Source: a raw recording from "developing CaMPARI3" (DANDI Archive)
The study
CaMPARI is a fluorescent calcium sensor that violet light converts permanently from green to red while calcium is high. Its fluorescence also dims reversibly on binding calcium, opposite in sign to GCaMP. The authors expressed CaMPARI1 and candidate variants in mice with viral vectors and compared them by two-photon imaging of the living visual cortex.

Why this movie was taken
It is one of many recordings for that comparison, and may be uneventful. Living mouse phpV7-4 (P60), CaMPARI1 variant 7 from a retro-orbitally injected PHP.N-capsid virus, about 60 µm deep by the recording's name, 950 nm excitation, during visual stimulation (type and timing not stored). Left: fluorescence (darker when calcium rises). Right: same area, fall below each pixel's 85th percentile in the clip, in noise units, white for dimming. The clip is 150 frames over 59.6 s, each averaging 12 raw frames (30 Hz, so 0.4 s), smoothed in time and space, most strongly at right. It is a small crop and excerpt chosen using the authors' traces, not a random sample. Faint flickering mottle is noise; movement, bleaching, stray light or vessel shadows can also show at right. No motion or bleaching correction is stated. Scale not recorded.

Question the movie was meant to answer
Does the variant's fluorescence change during visual stimulation, and if so where, when and for how long?

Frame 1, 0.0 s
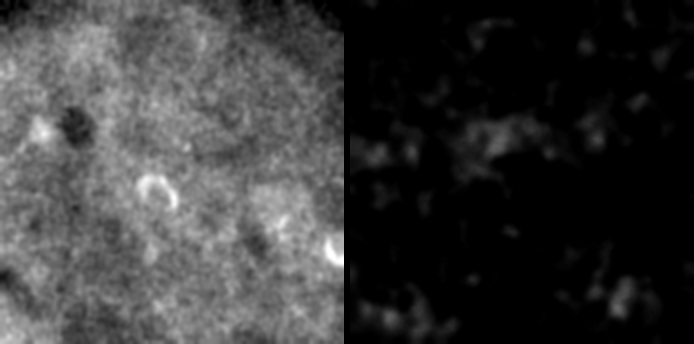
This is superficial visual cortex in a living mouse. At about 60 µm, probably layer 1, the tissue is mostly neuropil: apical dendrite tufts, axons and synapses, with sparse interneurons and astrocytes. The virus has delivered CaMPARI1 variant 7 broadly enough that the neuropil glows as a continuous, grainy meshwork. Two brighter crescents, each curving around a dimmer centre, are probably cell bodies with sensor in the cytoplasm and little in the nucleus, although cell type cannot be told here. The round dark gap beside a bright spot lacks sensor and could be a vessel in cross-section or an unlabelled soma.

When visual input drives spikes and synaptic potentials, calcium enters through voltage-gated channels and NMDA receptors. Calcium binding to the sensor's calmodulin should then dim its fluorescence, which should recover as pumps and exchangers clear the calcium. The experiment asks whether this variant reports such events, where and for how long.

At the start the tissue looks near its bright baseline. The dimming map shows only faint patches, the broadest in neuropil next to the central crescent cell rather than filling it. That could be weak local calcium activity, but noise or slight movement would look similar, and one frame cannot separate them.

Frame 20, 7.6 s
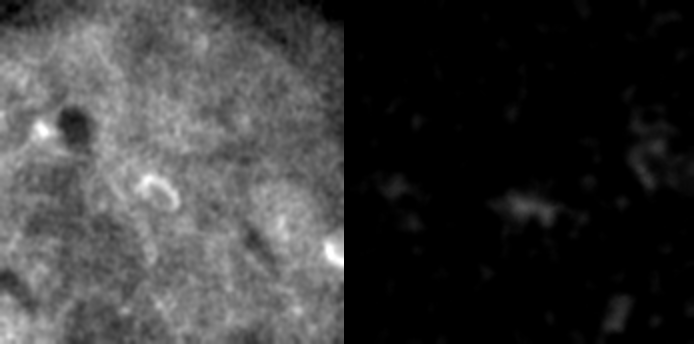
The neuropil shows no clear, sustained calcium response here. The faint dimming seen at the start fades over about 5 s, and the tissue is at its brightest at 4.8 s before slipping about 1.5% by 7.6 s. A weak calcium rise being cleared would look like this, but the patches differ little from the flicker.

The faint dimming changes place around the central crescent cell: first above it, then along its upper left flank, and by 7.6 s at its lower right edge. Movement does not easily explain this, because the fine structure of the field shifts by less than a third of an original pixel and stays equally sharp. Different axons and dendrites could be weakly active in turn, or this could be noise.

The cell's own rim dims about 5% by 3.6 s while its surroundings brighten slightly, and it is mostly back by 4.8 s. A small, brief somatic calcium rise is possible, but a dip this size is only a little beyond what noise gives in so few pixels. The dimming further right at 7.6 s is new but too weak to call activity.

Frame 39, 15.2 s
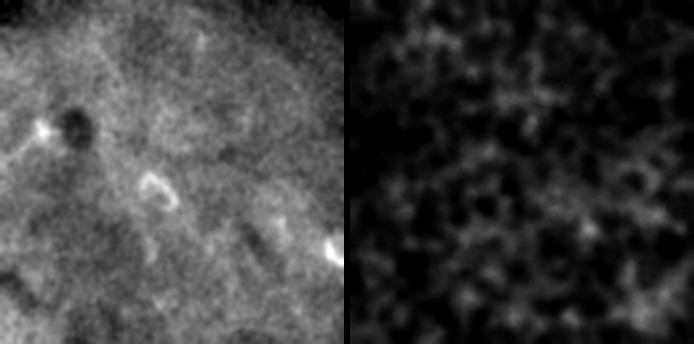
The neuropil has begun to dim weakly but broadly, the first change here that could be a population calcium response. Fluorescence slips a little from 7 to 9 s, with shifting patches near the central cell and further right, then falls about 3% from 12 s to 15.2 s, in two steps with a partial recovery between them. By 15.2 s the dimming is denser across the centre, the lower right and the upper left, and weakest at lower left. A spread over a second or so, without a front travelling from one cell, would fit many axons and dendrites receiving shared visual input, their calcium entry adding up as sensor binds it.

The central cell dims only as much as the neuropil around it, about 4% against 3%, so it shows no separate somatic response.

Defocus is a weak explanation, because the fine structure elsewhere stays as sharp as before. Bleaching, a laser drop or a loss of collected light could still dim everything. Recovery toward baseline would favour calcium over bleaching, though not over the other two.

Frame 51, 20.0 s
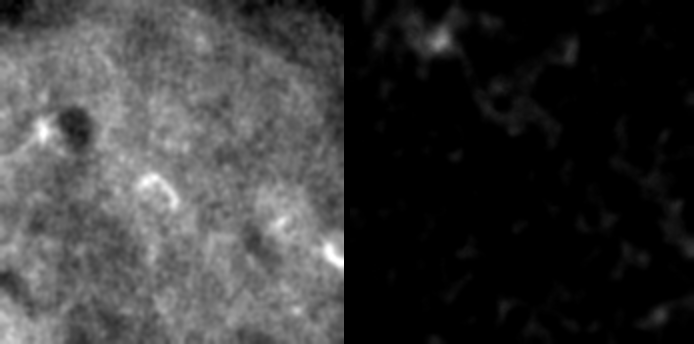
The neuropil has recovered almost to baseline, so the broad dimming was a reversible episode of several seconds. It was deepest at 15.6 s, and fluorescence has since regained about 3%. This argues against bleaching and fits calcium being pumped out of axons and dendrites and released from the sensor once shared input stops. Recovery is gradual and patchy: the tissue below the central cell largely clears by 18.4 s, the right side holds weak patches until 19.2 s, and by 20.0 s little remains.

Movement is not a strong rival here, because the fine structure shifts by only about a quarter of an original pixel and does not soften. The central cell brightens together with the tissue. A passing fall in laser power or collected light could also reverse, though it should not recover at different times in different places.

One patch of upper left neuropil stays dim while its surroundings recover. This could be prolonged local activity, or a shadow from the dark region beside it.

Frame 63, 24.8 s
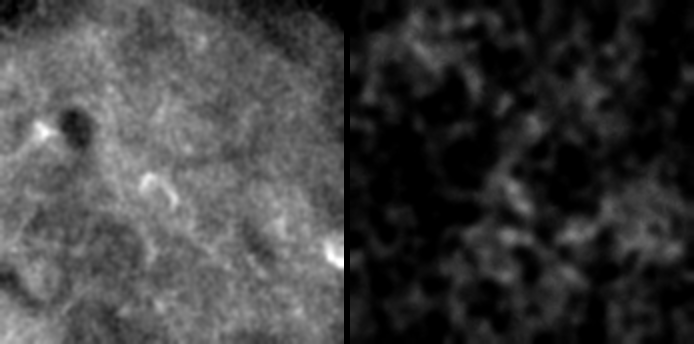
The neuropil begins a second broad dimming after about 4 s near baseline. Only small patches persist through 23.2 s. Dimming then appears below the central cell and at the right by 24.0 s, and covers much of the field by 24.8 s, when fluorescence is nearly 4% lower. This onset, about 11 to 12 s after the first, would fit another shared volley of visual input driving calcium into many axons and dendrites at once, but without stimulus times two episodes cannot establish a rhythm.

The central cell dims with it, and by more: its rim loses about 10% from 22 s to 24.8 s, against 4% in the neuropil around it. The loss runs along the whole arch and exceeds that of patches of the same shape elsewhere in the tissue. This is the best candidate so far for somatic calcium. Defocus is less likely, because other fine structures stay as sharp, although a small depth change at this one cell cannot be excluded.

The upper left patch weakens before the new episode but does not quite clear.

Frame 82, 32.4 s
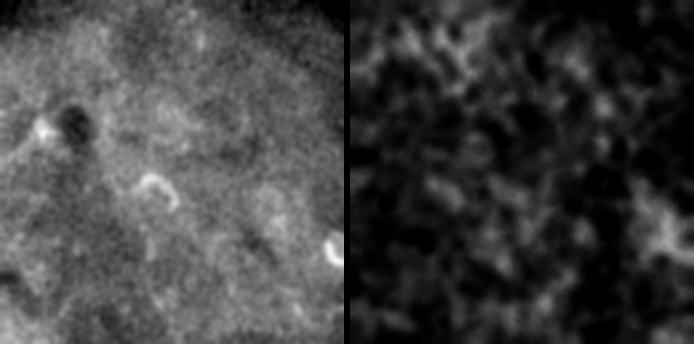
The second broad dimming has mostly reversed by 30.0 s. The central cell recovers first, regaining about 4% between 24.8 and 26.0 s while the neuropil beside it is unchanged, so its dip is not simply the tissue's.

Three patches of neuropil outlast the episode: one toward the right edge from 24.0 s, one below the central cell from about 22 s, and the upper left patch. These are good candidates for local calcium activity, because a laser drop or bleaching would not spare the tissue around them. Neighbouring axons and dendrites could be driven together, or an astrocyte could be active if it carries the sensor. The right-hand patch drifts outward by about half its own width over 6 s and by 32.4 s borders the crescent cell at the edge. That cell has moved by less than an original pixel, so displacement explains the drift poorly.

Broad dimming returns from 31.2 s, about 7 s after the second onset. The central cell again dims more than its surroundings, about 7% against 3% by 32.0 s, repeating the pattern at 24.8 s.

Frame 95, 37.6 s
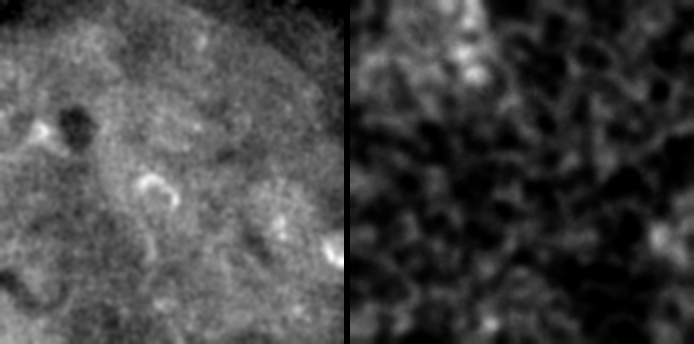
The neuropil remains dim across the field throughout this interval. It is lowest at 33.6 s, eases slightly at 34.8 s and is as low again at 37.6 s, so this episode is as deep as the earlier ones and longer. Sustained or repeated calcium entry could hold it down, as could a slower change in light.

On top of that, upper left neuropil intensifies to about 6% below its own best level relative to the field. Calcium in neighbouring axons and dendrites could do this. The patch also borders a persistently dark region, possibly a vessel shadow, so slow vessel dilation absorbing light is a real rival. Its two strongest spots at 37.6 s are little beyond noise.

The right-hand patch goes on moving outward onto the crescent cell, and the cell itself dims, about 7% below its 30 s level by 36.4 s. It shifts by less than an original pixel, so this could be a slow somatic calcium rise or the same process spreading through the surrounding neuropil.

The central cell partly recovers, regaining about 4% by 36.0 s.

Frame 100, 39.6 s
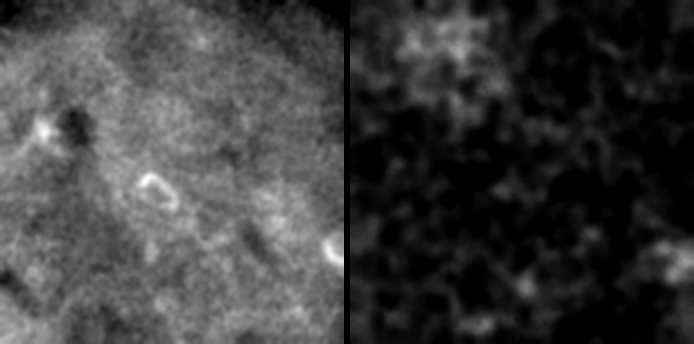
The whole field eases, and the upper left neuropil eases with it. Fluorescence is lowest at 38.0 s and regains about 1.5% by 39.6 s, which leaves the tissue still dimmer than in the clear period before 24 s. Calcium being cleared from many axons and dendrites, and released by the sensor, would look like this, but so would light returning to the field.

The upper left patch keeps most of its extra dimming. Its strongest spots merge at 38.4 to 38.8 s and soften, but relative to the surrounding tissue it is still about 6% below its best level at 39.2 s. Local activity, or a nearby vessel, is therefore still acting there.

At the right edge, dimming narrows onto the crescent cell, which stays about 6% dimmer than at 30 s without moving appreciably. A prolonged calcium rise in that cell is possible, though it is cut by the edge of the frame. The central cell shows only a small dip near 38.8 s.

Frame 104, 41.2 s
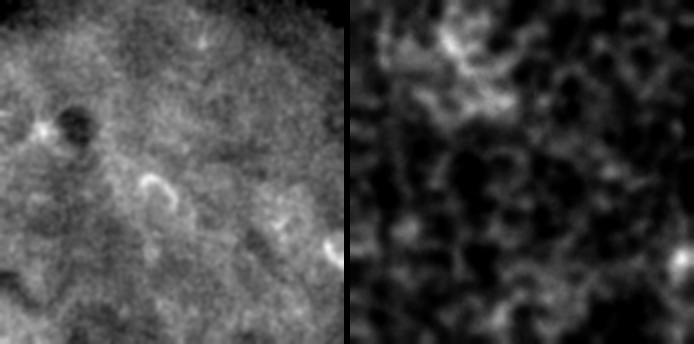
The neuropil starts a fourth broad dimming. The field is at its brightest of this stretch at 40.0 s, dimming spreads from 40.8 s, and by 41.2 s it covers much of the field, a fall of nearly 2%. Shared input into many axons and dendrites would fit. The central cell dims about 3.5%, roughly twice its surroundings, but this is small enough to be noise.

The upper left neuropil has not recovered. Its dimming narrows to a diagonal strand at 40.4 s, then strengthens and broadens. Renewed calcium entry into local axons and dendrites could do this, as could a vessel.

Dimming at the right edge is now concentrated on the crescent cell, which is about 7% dimmer than at 30 s and remains in place.

The fine structure of the field stays sharp and shifts by less than a third of an original pixel, so tissue movement is a weak explanation for the broad fall. Broad onsets now come roughly 7 to 11 s apart. Repeated stimulation could pace them, but so could spontaneous vasomotion, which has been reported near 0.1 Hz [PMC11023696].

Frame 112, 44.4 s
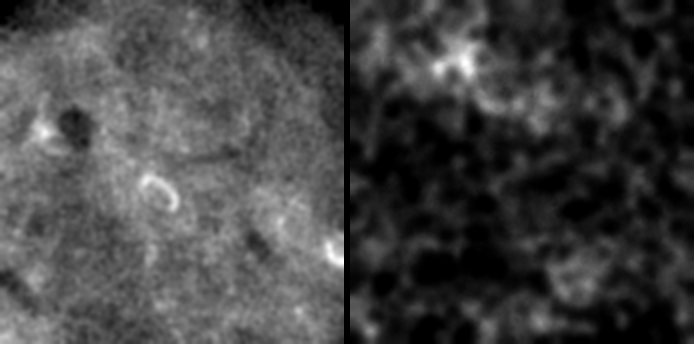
The upper left neuropil separates from the rest of the tissue while the broad dimming only half recovers. The field is lowest at 41.6 s, regains about half its loss by 43.2 s and is falling again by 44.4 s, so calcium, if that is what it reports, has not fully cleared.

Meanwhile the upper left dimming contracts to one strong focus, 8 to 9% below its own average relative to the field at 42.4 to 43.2 s. It is still strong at 44.4 s beside a weaker neighbour, with a faint band extending toward the right. It exceeds the noise elsewhere and hardly moves for 2 s, which suggests a local source: calcium in neighbouring axons and dendrites, in a cell body out of focus, or in an astrocyte if it carries sensor. A small vessel changing calibre is also possible.

A second, weaker patch appears in neuropil below and to the right of the central cell from 42.0 s. The right-edge cell recovers about 4% by 44.4 s, ending roughly 10 s of dimming, a plausible duration for a slow calcium rise.

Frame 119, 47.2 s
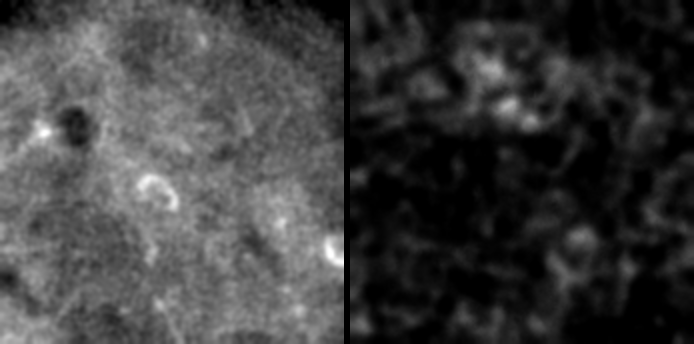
The strongest dimming in the upper neuropil changes place instead of simply fading. The whole field dims a little more and is lowest at 44.8 to 45.2 s, then partly recovers by 47.2 s. Through 45.2 s the upper left focus holds its position; it then weakens, and by 46.4 s the strongest spots lie along the band leading toward the central cell, where they remain at 47.2 s. Different axons or dendrites taking in calcium in turn could do this, each recovering as its calcium is cleared. A slowly spreading astrocyte signal is another guess.

This weakens my idea of one fixed local source. It also counts against a vessel widening at the dark border, because the patch as a whole moves away from that border as the tissue beside it recovers.

Movement is a weak rival, since the field stays sharp and shifts by less than a third of an original pixel during the handover. The central cell changes little, while the weaker patch at its lower right is still present.

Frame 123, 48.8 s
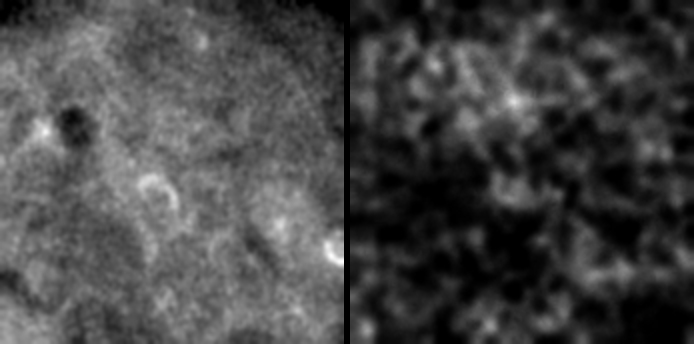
The neuropil enters another broad dimming, and the central cell body dims more than the tissue around it. Most tissue is at a partial recovery at 47.6 s as the upper spots weaken into a band. Dimming then builds through the upper neuropil from 48.0 s and reaches much of the field by 48.8 s, strongest near where the spots had been. Shared input driving calcium into many axons and dendrites would fit.

Over the central cell, dimming is U-shaped at 48.4 s and largely fills the soma by 48.8 s. Its rim loses about 6.5% in 1.2 s against 2% in its surroundings, and it keeps its place and shape. Together with similar falls at 24.8 and 32.0 s, this makes a somatic calcium response more likely. The bright spot beside the dark gap also fades, so a small depth change is not excluded, but fine structure across the field stays equally sharp.

Since 24 s, broad onsets have recurred about every 7 to 10 s. Stimulation or vasomotion could set that interval.

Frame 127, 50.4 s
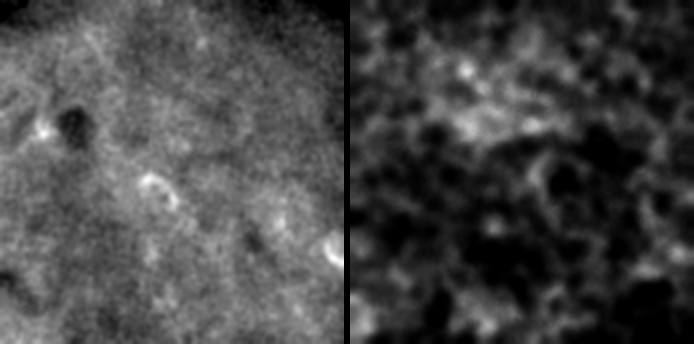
The broad dimming persists here, with the upper neuropil its main site. The field is lowest at 49.6 to 50.0 s and has barely begun to recover by 50.4 s. Scattered dimming gathers from 49.6 s into a compact patch above the central cell, with strong spots by 50.4 s, while tissue lower down dims less. Neighbouring axons and dendrites that keep taking in calcium while others clear it would look like this; a small vessel is also possible.

The central cell recovers on its own schedule. Its rim regains between 3 and 4% from 49.2 to 50.4 s while the neuropil around it does not brighten at all. A soma pumping out calcium while the tissue stays dim would do this, and a field-wide change in light would not. The filled-in dimming lasts about a second, brief for this slow sensor, so the response is small and not certain. A thin dim crescent just outside the cell's right flank at 50.4 s is no stronger than mottle elsewhere, and the cell has shifted by well under an original pixel.

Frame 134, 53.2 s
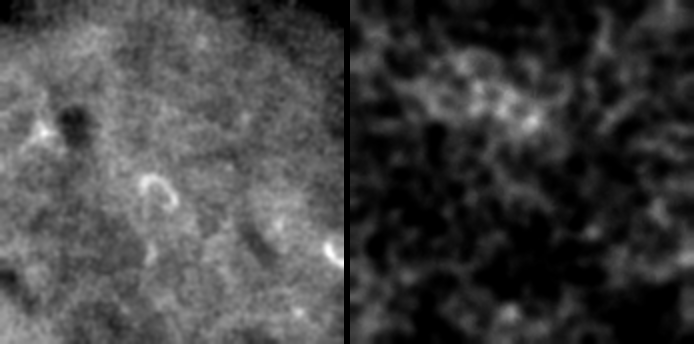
The upper neuropil holds its dimming, so this local response has lasted over 3 s since it became compact at 49.6 s. The rest of the field is less affected but has not returned to baseline. The patch is strongest around 50.8 s and softens by 51.2 s; by 52.4 s it lies in a broken ring around a less affected centre, and by 53.2 s it has shifted toward the central cell as a chain of spots. Neighbouring axons and dendrites taking in and clearing calcium in turn could do this, though the ring matches no clear cell in the fluorescence and may be smoothed noise.

The central cell dips again, losing about 3% from 50.4 to 52.8 s while its surroundings brighten slightly, and it is recovering by 53.2 s. The dip is small, but it is the cell's own. The right-edge cell stays about 5% below its level at 30 s.

Tissue movement remains too small to explain the patch, since the field shifts by less than a third of an original pixel. A vessel change is still possible.

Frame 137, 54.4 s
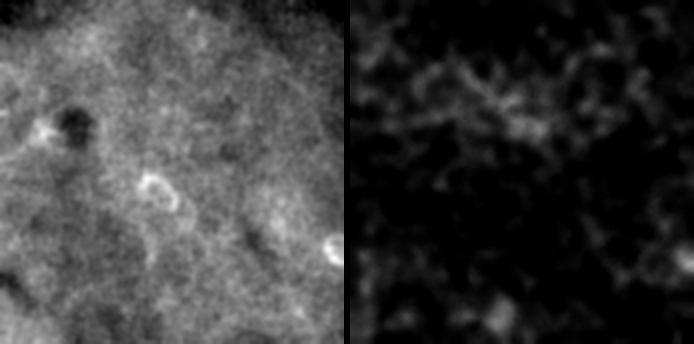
The neuropil is recovering across the whole field, and the upper patch recovers with it, ending a local dimming of about 7 s. Its strongest spots still form a chain at 53.2 s, thin into strands around a less affected centre by 54.0 s, and by 54.4 s leave a weak patch above the central cell. The gradual decline, with no single edge retreating, fits calcium being cleared from many axons and dendrites and released by the sensor.

The central cell brightens by about 5% from its 52.8 s low, roughly twice its surroundings, as a soma clearing its own calcium would. Its fuller outline comes from this brightening, not from a shift, because the cell moves by well under an original pixel.

The right-edge cell does not join the recovery and stays about 5% dimmer than at 30 s. That could be calcium held in this cell, or a local change at the frame edge. A small patch of neuropil near the lower edge also stays dim as its surroundings clear: perhaps local calcium, though it is weak.

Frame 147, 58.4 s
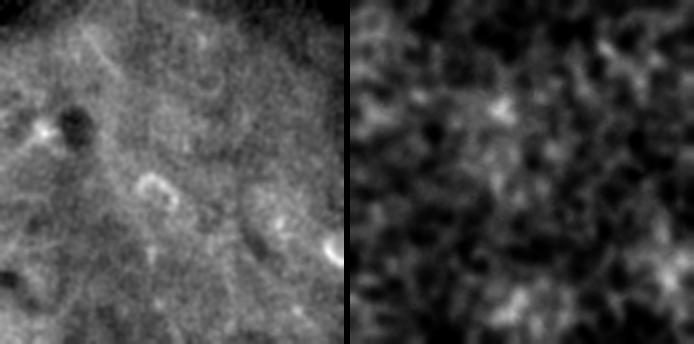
The neuropil returns almost to baseline, then enters another broad dimming, among the strongest yet. The upper patch largely clears by 55.6 s, as expected if axons and dendrites pump out calcium. At 56.8 s the tissue is within about 1% of its brightness at the start, so bleaching has been slight. Weak dimming regathers above the central cell by 57.2 s and spreads by 57.6 s; by 58.4 s it covers nearly the whole field, a fall of about 4% in 1.6 s. Shared visual input could drive such synchronous calcium entry, but so even a change could also come from a laser or collection loss.

The central cell dims much more than its surroundings, about 10% against 4%, in the same 1.6 s. Scaling all light down equally would not do that, and the cell stays in place, so a somatic calcium response is again plausible.

The right-edge cell dims from 56.0 s, before the rest, so it may be partly independent. The lower patch forms a brief ring, fades, then returns. This onset comes about 9 s after the last.

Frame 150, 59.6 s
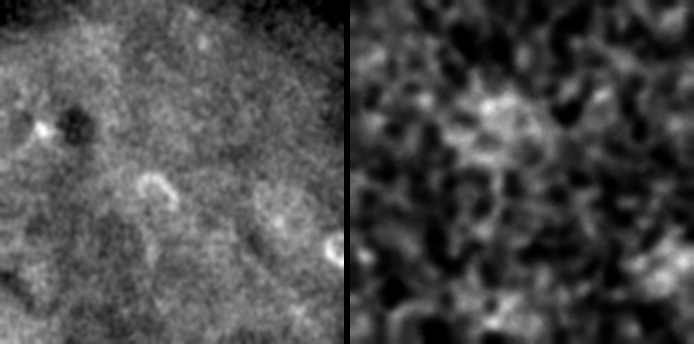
The neuropil reaches its lowest fluorescence of the clip at 58.8 s and stays there to the end. The dimming is field-wide, and on top of it three sites are strongest: the upper neuropil above the central cell, the tissue around the right-edge cell and a patch near the lower edge. The upper site widens from a small focus to a band by 58.8 s and a broad, gapped patch by 59.6 s. Calcium entering many axons and dendrites, and more of it locally, could build this way. The unevenness argues against laser loss alone, though loss of light could still add to the common part.

The central cell starts to recover, regaining about 2% after 58.8 s while its surroundings do not, as it did near 50 s. The final frame is noisier, so its fine texture means little.

Recovery of the neuropil is not recorded. Overall, the variant may report recurrent neuropil activity lasting seconds and small, brief responses in the central soma, but without stimulus times none of it can be tied to vision.

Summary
In this superficial neuropil, probably layer 1, visual input should drive calcium into axons and dendrites. CaMPARI1 variant 7 dims as it binds calcium and should brighten as pumps clear it. The tissue is brightest near 5 s. Broad dimming of about 3 to 4% appears from 12 s and reverses by 20 s, recurs at 24 s and mostly clears by 30 s. From 32 to 53 s the field stays dim with only partial recoveries (40.0 and 47.6 s). It returns almost to baseline at 56.8 s, then falls to its lowest at 58.8 s. Local patches add to this: upper left neuropil from about 17 s, its strongest part moving toward the central cell by 50 s, and a right-hand patch from 24 s that drifts outward onto the edge cell. The central soma dims with the broad episodes, more deeply than its surroundings. Recovery at 56.8 s leaves little room for bleaching. The field shifts by less than a third of an original pixel and stays sharp, so movement is not the main cause.

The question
Partly. Fluorescence does change. Broad episodes take 1 to 2 s to develop and last several seconds or longer. Local patches hold one site for about 7 to 27 s and dim it a further 5 to 7%; the strongest are upper left (43 s), upper central (51 s) and right (27 s). The central soma loses about 6 to 10% at 24.8, 32.0, 48.8 and 58.4 s, against 2 to 4% in its surroundings, and begins to recover within about a second. That is a plausible somatic response, but smaller than the roughly 14% dips of somata in other recordings of this set. The right-edge cell dims about 7% from 32 to 43 s. The movie cannot show that any of this is calcium or visually driven: stimulus times are missing, and changes in light, vessel calibre or a small depth shift could contribute.

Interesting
1. Patches of upper and right-hand neuropil stay dim for many seconds while slowly changing place. Different axons and dendrites may be active in turn. Astrocytes are another guess: in rat layer 1 their calcium events have a median duration of 22 s [PMC2424136], but whether they carry this sensor is unknown. Confidence that the patches are real is moderate to high; that they are calcium, low. Test with cell-type-specific sensor, a calcium-insensitive second fluorophore and labelled plasma.

2. Broad dimming recurs every 7 to 11 s. In published CaMPARI recordings, gratings repeated every 8 or 12 s [PMC9871923], and spontaneous vasomotion occurs near 0.1 Hz [PMC11023696], so either could pace it. Confidence is low, with few, uneven episodes. Test with stimulus times, vessel diameter and a laser power monitor, with and without stimulation.

3. A bright spot beside the round dark gap is a small body with several processes, one running along the gap. It could be a perivascular cell, an astrocyte or a dendrite beside a vessel. Its contact is fairly clear in this plane; its identity is a guess. Test with a stack, plasma dye and cell-type markers.

